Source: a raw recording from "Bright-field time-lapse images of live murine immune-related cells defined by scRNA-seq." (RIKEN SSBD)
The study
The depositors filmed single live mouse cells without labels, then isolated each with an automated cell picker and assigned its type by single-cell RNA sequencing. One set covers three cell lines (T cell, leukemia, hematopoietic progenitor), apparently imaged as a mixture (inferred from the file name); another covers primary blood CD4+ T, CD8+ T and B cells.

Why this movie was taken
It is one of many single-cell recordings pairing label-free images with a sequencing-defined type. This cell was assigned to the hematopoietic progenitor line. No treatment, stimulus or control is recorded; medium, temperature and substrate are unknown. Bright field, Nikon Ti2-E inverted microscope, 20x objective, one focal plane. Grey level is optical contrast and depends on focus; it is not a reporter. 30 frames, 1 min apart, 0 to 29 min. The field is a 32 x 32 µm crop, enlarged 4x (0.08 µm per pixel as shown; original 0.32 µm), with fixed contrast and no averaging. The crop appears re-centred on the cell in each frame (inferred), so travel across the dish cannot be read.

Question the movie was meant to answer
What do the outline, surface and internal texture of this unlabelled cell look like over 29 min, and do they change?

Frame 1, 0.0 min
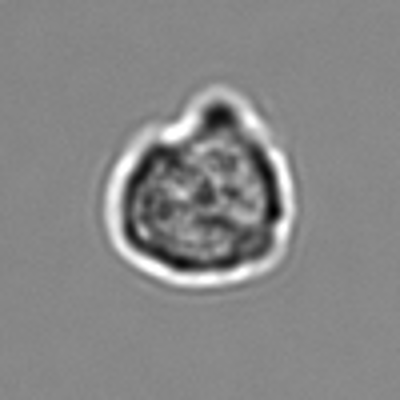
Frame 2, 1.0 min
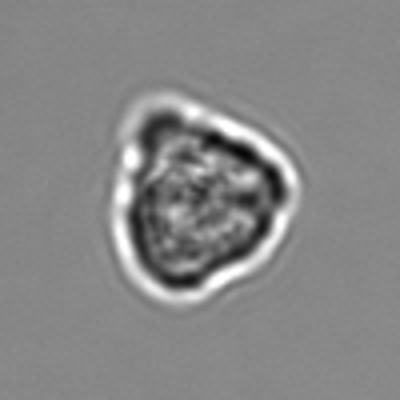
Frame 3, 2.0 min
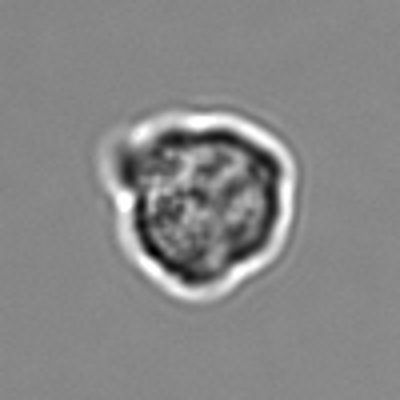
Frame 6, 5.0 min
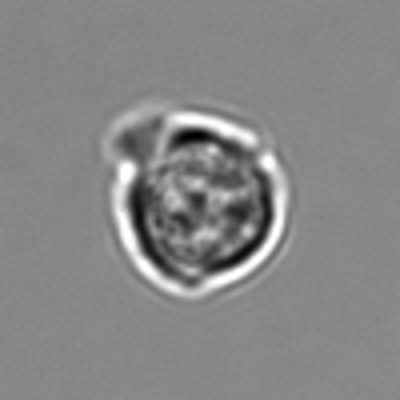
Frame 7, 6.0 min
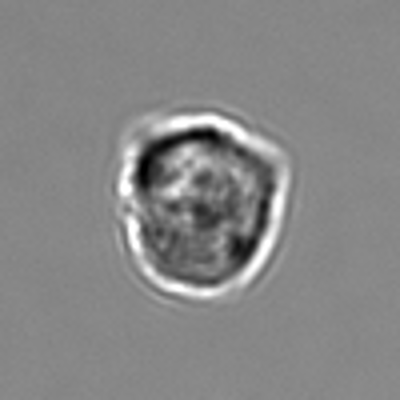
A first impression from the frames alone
Protrusions keep to one half of the cell in the dish frame, despite turning and apparent changes of site. In the frames, nearly every distinct lobe lies in the sector from the top round to the lower left: 0-5, 10-12, 14-15, 16-17, 18-22 and 25-27 min, and the point at 29 min. The opposite half shows mostly low corners or faint caps (1, 4, 14, 27-28 min). The notes follow lobes in the body frame, and between 15 and 18 min and from 23 min on that frame is partly lost because the interior match fails. A bias in the dish frame would be a different kind of order. Inference: the cell may sense an outside asymmetry (contact, adhesion, gradient or slow flow), or it may be migrating with a trailing uropod on that side, hidden by the re-centred crop. A slowly turning lasting pole would also give clustering, and tilted illumination could make lobes on one side easier to see.

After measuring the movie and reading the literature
One-sided bumps fit a slowly drifting site
In this one blood-progenitor cell most large bumps appear on the upper to lower left, but no more one-sidedly than one slowly wandering bump site would give, and in some minutes the bump turns partly with the cell's interior, so an outside cue is not needed, though not excluded.

Tests that came out against my reading or could not be run come first. Co-rotation of bump and interior was found in 1 cell and in 0 of 5 other movies: two had too few matches, three gave no effect (p = 0.25-0.40), and an earlier attempt in plate9_31 gave a weak negative correlation. Masking the bump while measuring rotation cut the support to p = 0.03-0.06. Over 10-16 min the bump slips ahead of the interior. Travel, neighbours and stage position cannot be recovered, so an outside cue cannot be tested directly.

The bumps the first reader listed are real, 1-2.5 µm above a fitted circle. Their one-sidedness is modest. The largest bump is in the favoured half in 20 of 30 frames, while mean outline excess is about equal on both sides. The tallest peaks are more clustered (11 frames, vector length 0.63), so the eye was not wrong. But a site wandering with the same step sizes clusters as strongly, even when only the reader's left-side bumps are kept (p = 0.60). In 0 of 5 other movies does any side exceed that null, and their preferred halves differ.

The bump drifts. Its tracked angle moves from top to lower left at about 8 degrees per minute between 10 and 27 min. In the first minutes it turns with the interior: +39 with +47, +30 with +27, and 69 with 73 degrees over 0-2 min. Across 12 matched steps r = 0.90. Consecutive outlines correlate 0.32 as seen, 0.49 after interior rotation, 0.20 after the opposite rotation (p = 0.0002), though only 7 of 15 steps improve, because most turns are small. Later the interior turns about 30-35 degrees while the bump moves 63 (10-14 min), so part of the drift is movement along the cortex or a new bump.

The simplest account is an intermittent protrusive site that drifts slowly, partly by turning of the cell (about 60%). What turns the cell, and whether one site persists, is untested.

Imaging could contribute. One focal plane hides bumps above or below and turns three-dimensional rolling into slip or lost matches. The re-centred crop removes travel but cannot by itself create rotation. Enlargement smooths the 0.32 µm pixels and adds no detail. One-minute sampling may alias fast turns.

The record is silent and no paper was found. The nearest opened work, PMC5531424, already shows progenitors switching between round and polarised forms. What is new is one small measurement in one cell, so I score it low.

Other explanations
1. External cue holding protrusions on one dish side. For: 20 of 30 largest bumps in one half; higher peaks more clustered; the lobe slips relative to the interior in 10-16 min. Against: no excess over a wandering site, lobe angle moves through about 150 deg, early co-rotation. Surroundings and stage position are lost, so not excluded. About 10%.
2. Trailing uropod of a migrating cell, travel hidden by re-centring. For: uropods are known in progenitors. Against: lobes retract within minutes and no elongated front-rear shape is seen. Not testable here; it overlaps the best explanation. About 12%.
3. Unrelated blebs at changing sites, clustered by chance. For: outline memory gone by 2 min in the dish frame, slip. Against: ordered drift, early co-rotation. About 13%.
4. Viewing artefact (tilted illumination, focus). For: single plane, so lobes rolling above or below focus are missed or faint. Against: the rim is not specifically brighter on the favoured half, right-side bumps are detected, other movies prefer other halves. About 5%.

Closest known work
Nearest opened: PMC5531424 (opened, find passages): human CD34+ cells in time lapse switch between round and polarised forms with uropods. Same: a changeable polar protrusion in a blood progenitor. Differs: primary human cells, hours to days, no protrusion angle or rotation in the passages read. Left as new: only the angle-versus-interior measurement in one mouse cell.
PMC2794375 (opened, passages): flotillins are asymmetric in resting leukocytes and concentrate in uropods, CD34+ cells included. Same: a possible basis for a lasting pole. Differs: fluorescence, no turning cell.
PMC2808253 (opened, passages): microtubule-disrupted T cells bleb at multiple sites with unstable uropods. Same: persistence of a protrusive site. Differs: drug-treated migrating cells.
PMC3212573 (opened, passages): Dictyostelium side bumps travel rearward at about 13 µm/min. Same: bumps shifting along the surface, as in the slip. Differs: much faster, another organism.
PMC9337749, PMC4328143 (search abstracts only, not opened): bleb positioning; stable polar bleb.

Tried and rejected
First contour included the diffraction ring; replaced and repeated at four thresholds. Rotation method recovered a synthetic +25 deg turn; null from frames 10-16 min apart. First cross-movie script returned nothing, rerun lighter. On second check, lobe-masked rotation, longer gaps and the lobe-free test in all five other movies were run; they weakened my first claim that the lobe simply rides with the cell, which is withdrawn in that form. Body-frame chaining over the whole movie abandoned. Lobe angles in low-contrast movies are near noise.

